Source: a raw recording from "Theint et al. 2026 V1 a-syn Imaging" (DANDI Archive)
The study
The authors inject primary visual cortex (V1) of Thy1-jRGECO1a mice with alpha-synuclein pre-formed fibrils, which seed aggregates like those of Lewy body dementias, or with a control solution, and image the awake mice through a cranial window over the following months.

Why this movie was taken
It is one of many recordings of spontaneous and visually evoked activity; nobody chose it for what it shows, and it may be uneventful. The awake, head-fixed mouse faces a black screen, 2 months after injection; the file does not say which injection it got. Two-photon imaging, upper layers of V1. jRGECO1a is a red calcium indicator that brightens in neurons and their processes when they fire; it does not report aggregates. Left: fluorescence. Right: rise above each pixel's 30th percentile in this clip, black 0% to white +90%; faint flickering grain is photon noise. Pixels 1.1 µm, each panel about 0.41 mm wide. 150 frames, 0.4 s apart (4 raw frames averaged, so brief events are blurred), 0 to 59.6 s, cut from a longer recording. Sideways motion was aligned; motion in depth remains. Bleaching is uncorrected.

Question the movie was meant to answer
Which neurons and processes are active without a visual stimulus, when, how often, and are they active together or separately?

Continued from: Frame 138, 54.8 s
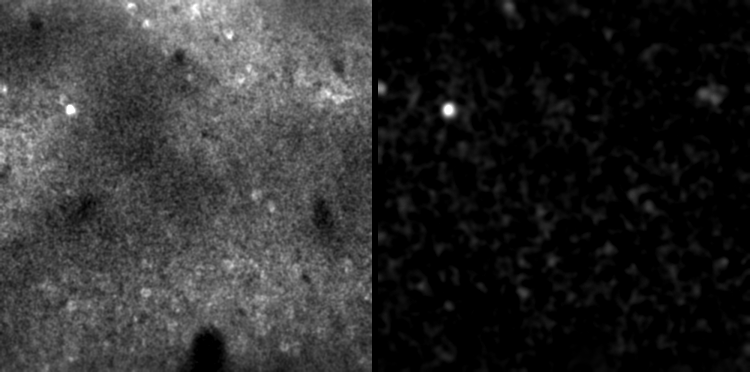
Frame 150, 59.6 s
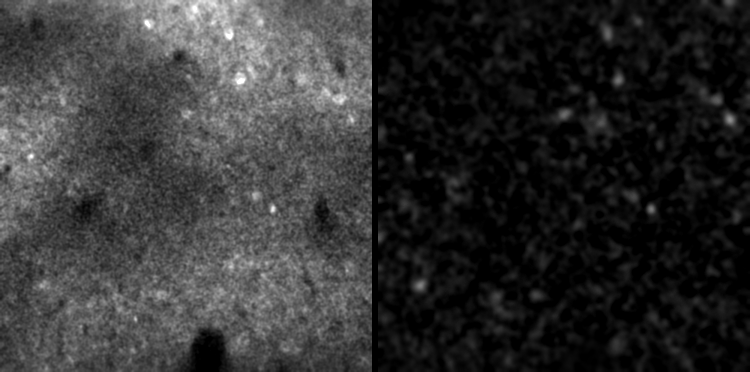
The network ends the clip as a changing set of sparsely firing neurons, without another strong co-active state. The intense upper-left cell has faded by 55.6 s, when two upper neurons and a lower-left group, including the long-active cell, brighten over modestly raised neuropil. That cell peaks at 56.0 s and is still strong at 56.4 s while the neuropil falls and its neighbours drop out. A left-of-centre neuron about 100 µm away is active with it; by 57.2 s one is gone and the other weak. Shared input may start such episodes, but each cell's firing ends separately.

Later activity is weaker: a far-right source at 57.2 s, another modest neuropil rise at 57.6 s, an upper central source at 58.0 s, then the upper-left repeat firer at 58.8 s. The upper-right ring brightens from 58.4 s, peaks at 59.2 s and is fading at 59.6 s while the plane stays steady, so the clip ends with a burst in a neuron that fired in its first seconds.

Over this minute, sparse, mostly staggered firing is better supported than synchronous bursting, but it cannot reveal which injection the mouse received.

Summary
Layered on a diffuse neuropil of dendrites and axons, Thy1-jRGECO1a neurons, mainly pyramidal, signal spiking through calcium entry and fast sensor clearance (half-decay 0.11-0.18 s in other Thy1 mice, PMC6181368). Without a visual stimulus, recurrent, thalamic and arousal-related inputs probably set when they fire. The network alternated between sparse single-cell firing and broader rises. Scattered neurons joined raised neuropil at 5.6, 15.6–17.2, 32.4–33.6, 37.6 and 46.4 s, but peaked and faded at different times. Other cells fired without a raised neuropil, including the upper-right ringed neuron at 6.8 s, an upper-left one at 26.4 s and its neighbour at 54.8 s. A lower-left group brightened together at 33.6 s and partly persisted to 34.4 s. The deepest quiet came at 3.2, 18.0, 36.0 and 41.2 s, with the focal plane steady, so it was probably neural. Another lower-left neuron was bright through most of 46.0–56.4 s, and the ringed neuron fired again at 59.2 s. The tissue moved clearly in depth only in three episodes, about 12.4–17, 32–34 and from 45.6 s into the mid-50s, with a small offset at the start.

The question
The movie answers this partly. Neurons fire spontaneously, mostly as a sparse, changing set with staggered timing. While the plane was steady, more cells were active when the neuropil was higher, but only weakly (rank correlation about 0.36), and the number active together did not clearly exceed what independent timing would give. Separate firing is clearest at 6.8, 26.4 and 54.8 s; partial co-activity appears at 5.6, 37.6 and, less securely, 15.6, 33.6 and 46.4 s. Several neurons recur: the upper-left cell and the central cell in roughly ten bouts each over the minute, and the upper-right ring at 5.6, 6.8, 10.0, 12.0, 25.6 and 59.2 s. Averaging over 0.4 s hides spike order, silent stretches of cells out of the plane cannot be scored, and most processes cannot be assigned to a parent cell. Nothing here identifies the injection.

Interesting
1. A lower-left neuron was bright at 0.4, 14.4 and, with pauses, 46.0–56.4 s, mostly when the plane was displaced. It may fire in long bouts, or lie just outside the usual plane and be seen only when the tissue moves. Its dip at 49.6 s in a steady displaced plane shows real firing changes; how long it fired otherwise is unknown. Volumetric imaging would test it.

2. The strongest neuropil rises (16–17.2 and 32–33.6 s, about 11% above the usual level) coincided with depth movement, and the two reached nearly the same plane, lighting many of the same cells. From 47 to 54 s the plane was still displaced but the neuropil was at its usual level, so displacement alone need not raise it. Running can shift the brain in depth by several micrometres (PMC7318612). In darkness, 28% of V1 excitatory neurons responded to running, against 47% during visual stimulation (PMC5030095). Movement-linked drive is therefore plausible but unproven. Running and pupil records with a calcium-independent reference fluorophore would separate these.

3. The upper-right ringed neuron fires in short bursts at its own times, and at 58.4–59.6 s it rises to one of its highest levels while the network is otherwise weak. Its ring disappears when the plane is displaced, so its silence around 14 and 46 s is not evidence of quiet. I am confident in the bursts; whether they depend on arousal or local input is unknown. Targeted recording with pupil tracking could test it.

